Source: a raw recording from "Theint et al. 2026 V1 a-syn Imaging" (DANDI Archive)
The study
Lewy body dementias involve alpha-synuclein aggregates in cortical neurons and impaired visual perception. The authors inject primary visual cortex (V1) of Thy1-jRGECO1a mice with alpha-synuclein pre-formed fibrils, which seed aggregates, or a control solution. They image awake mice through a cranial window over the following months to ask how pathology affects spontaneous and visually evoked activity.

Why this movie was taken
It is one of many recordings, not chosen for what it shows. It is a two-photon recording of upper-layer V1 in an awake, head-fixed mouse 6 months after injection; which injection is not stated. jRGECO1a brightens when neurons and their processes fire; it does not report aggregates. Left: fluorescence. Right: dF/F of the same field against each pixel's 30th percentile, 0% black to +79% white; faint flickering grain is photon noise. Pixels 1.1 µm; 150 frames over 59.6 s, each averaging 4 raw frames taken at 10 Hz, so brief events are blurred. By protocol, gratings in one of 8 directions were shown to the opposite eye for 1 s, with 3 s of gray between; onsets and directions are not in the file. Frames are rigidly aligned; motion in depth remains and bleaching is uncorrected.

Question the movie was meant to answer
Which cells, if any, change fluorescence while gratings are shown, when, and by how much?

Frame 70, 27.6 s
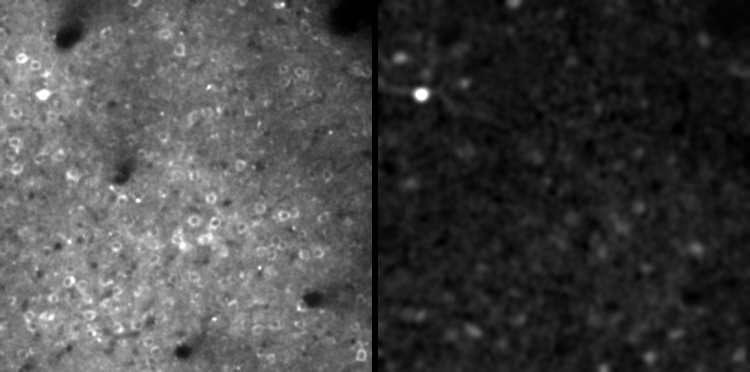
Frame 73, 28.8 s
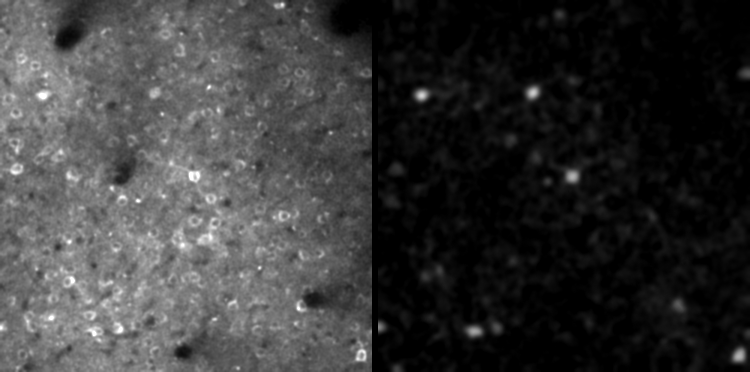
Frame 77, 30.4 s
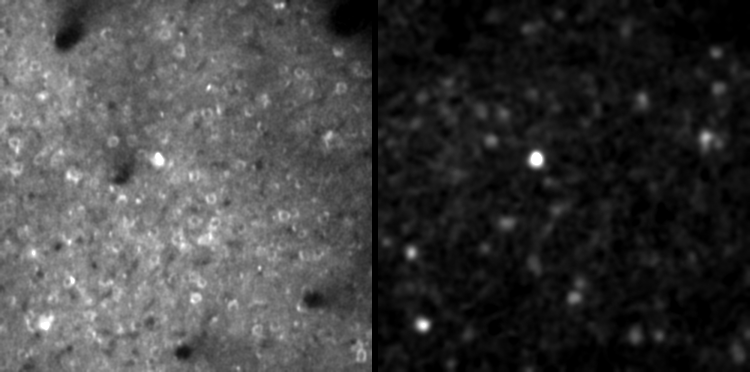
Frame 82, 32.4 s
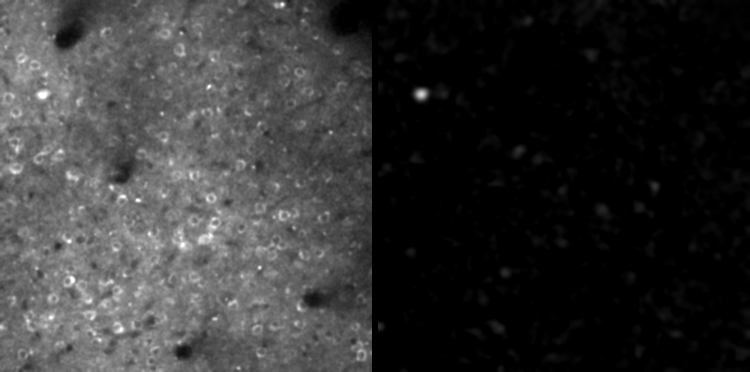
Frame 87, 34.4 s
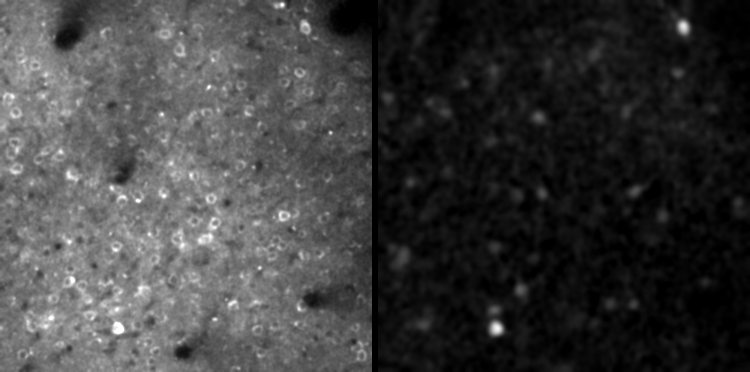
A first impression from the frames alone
Two multi-cell patterns recur in the same order: A at 28.8 s then B at 30.4 s, and again A at 51.6 s then B at 54.4 s. Seen: the 28.8 and 51.6 s dF/F maps share about five spots at matching positions. In both, the upper-left neuron is falling while the upper cell is bright. The 30.4 and 54.4 s maps share another set of about five, including the lower-left flaring soma, which is also bright in raw fluorescence both times. The notes linked only single cells or one pair across these times. A returns after 22.8 s and B after 24.0 s, with A-to-B lags of about 1.6 and 2.8 s, so the order is kept but the timing stretches. Known: cortical ensembles can recur in spontaneous and evoked activity. Inference: this could be a reactivated assembly sequence, two gratings shown in the same order, or a shared state change. Two occurrences picked by eye are weak evidence.

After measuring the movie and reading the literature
Two groups of visual neurons fire twice, in order
In one minute of imaging in an awake mouse's visual cortex, one group of cells fired and then a second group fired, and about 24 seconds later both did so again in the same order; the second group returned at the same point of the 4-second picture cycle, while the first came somewhat earlier, and why is not settled.

What cannot be tested here comes first: the file has no grating directions or running record, and no other movie shows these cells (0 of 5). The causes below are inferred.

Seen: one group of cells (A) is followed by another (B), and both return about 24 s later in the same order, 2 of 2 passages. The two B passages and the two A passages are the most alike distant frames of the minute (r=0.56-0.66); A against B gives 0.08-0.21. A six-frame run reaches 0.50. Shifting correlated groups of cells as units, which keeps their synchrony, never reaches it in 300 trials at any of four group sizes. Nine A-only and 17 B-only regions take part, and raw crops show the same cells. One central soma in the first reader's match was a different cell.

The picture carries a clock. In 15 of 15 cycles the whole field, vessels included, brightens by the same amount every tenth frame, as leaking screen light would. B returns after 60.05 frames, six cycles, and 14 of 17 B regions have lags of 59-61. A returns after 57.4 frames; 7 of 9 have lags below 59 and none reaches 60. The gap between them grows from about 1.1 to 2.2 s, but only marginally.

My reading is that B is a repeated response to a similar grating (45%). B fires strongly in 2 of 15 cycles, about what one of eight directions predicts, and the rest of the field matches best at the same lag. Against it, a lag this near a whole cycle arises by chance 29% of the time, this movie's overall clock response is not significant, and response delay after the mark differs among movies.

A's cause is open. Both passages lie in shaken periods, suggesting movement or arousal. But neither set follows shaking elsewhere, and both are silent early in the first bout. A stretched internal sequence remains possible; order inside A is not kept.

Processing could not create the pattern: alignment and fixed contrast do not copy spots, no frames repeat, and neighbours stay dark. Four-frame averaging limits timing to 0.4 s, and a 60 s excerpt limits the count to two. Background focus was unusually alike at the two times, but regressing it out leaves the match.

The source paper could not be opened. The nearest paper opened, PMC11015011, already describes V1 ensembles recurring with gratings. What is left as new is one two-group order seen twice. The full recording with stimulus log and running data would settle it.

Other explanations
(a) Movement or arousal bout drives both sets, about 25%. For: frame sharpness drops at about f57-77 and f127-138, covering 2 of 2 events; correlation with shaking 0.42 (A), 0.47 (B). Against: outside the events it is -0.14 and -0.01, and in the first 9 frames (f57-65) of the first bout both sets are silent (-0.18, 0.09); motion itself best matches at lag 62. A combination, bout-raised gain on a B grating response, is possible and untested. (b) Internally reactivated, stretched sequence, about 20%. For: strong only at these times, order kept 2 of 2, cluster-preserving null excluded. Against: order inside A not kept, stretch marginal, A-before-B twice is weak evidence of order. (c) Two gratings in the same order, or early and late responses to one, about 7%. Against: A-to-B 1.1-2.2 s is shorter than the 4 s cycle; A half-rise is 2 frames after the mark, then 2 before it. But A's lag interval stops only just short of 60. (d) Shared focal depth or motion artefact, about 3%. For: static background is unusually alike (0.27-0.30, above 99.7% of pairs). Against: A and B pairs remain among the top residuals after regressing it out; other low-sharpness pairs average -0.035; cells flare by up to 136% while neighbours do not. (e) Screen light producing A/B spots: rejected, it is uniform and not at their peaks.

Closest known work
Nearest, PMC11015011 (opened): layer 2/3 V1 ensembles in awake mice recur with random repeats of eight grating directions, with small trial-to-trial variability and running effects. Same: co-active sets recurring with gratings. Differs: known stimulus times, many repeats, no two-set order. Left as new: only one two-set order with B near the cycle and A earlier, seen twice. PMC8376248 (opened): recurring V1 ensembles in spontaneous and evoked activity by frame similarity; GCaMP, one direction, weeks. PMC10212951 (opened): stimulus-specific response order in monkey visual cortex kept when absolute timing changes; natural scenes, electrodes, shorter times. PMC6181368 (opened): Thy1-jRGECO1a grating responses, half-decay about 0.11-0.18 s, so the gap is not indicator lag. PMC5030095 (abstract only): locomotion raises V1 pyramidal visual responses.

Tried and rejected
Fixed 8-trial order as the cause of the 24 s lag: lag 80 dominates in 703 and 971 but not here. A third clear A-to-B passage: template A reaches about 0.3 (f21, f41-47, f81-84), B 0.31 only at f129, inside the second A passage. A as a simple movement set: dropped after a check, since it does not follow shaking outside the events. A doubled gap as an established fact: narrowed to marginal after a check. Registration to same-mouse movies failed at all rotations and flips tried; positive controls 0.97 and 0.96. Latency-order correlation (rho 0.88, n=29; less selected 0.69, n=24) not used, because it mainly restates A against B.

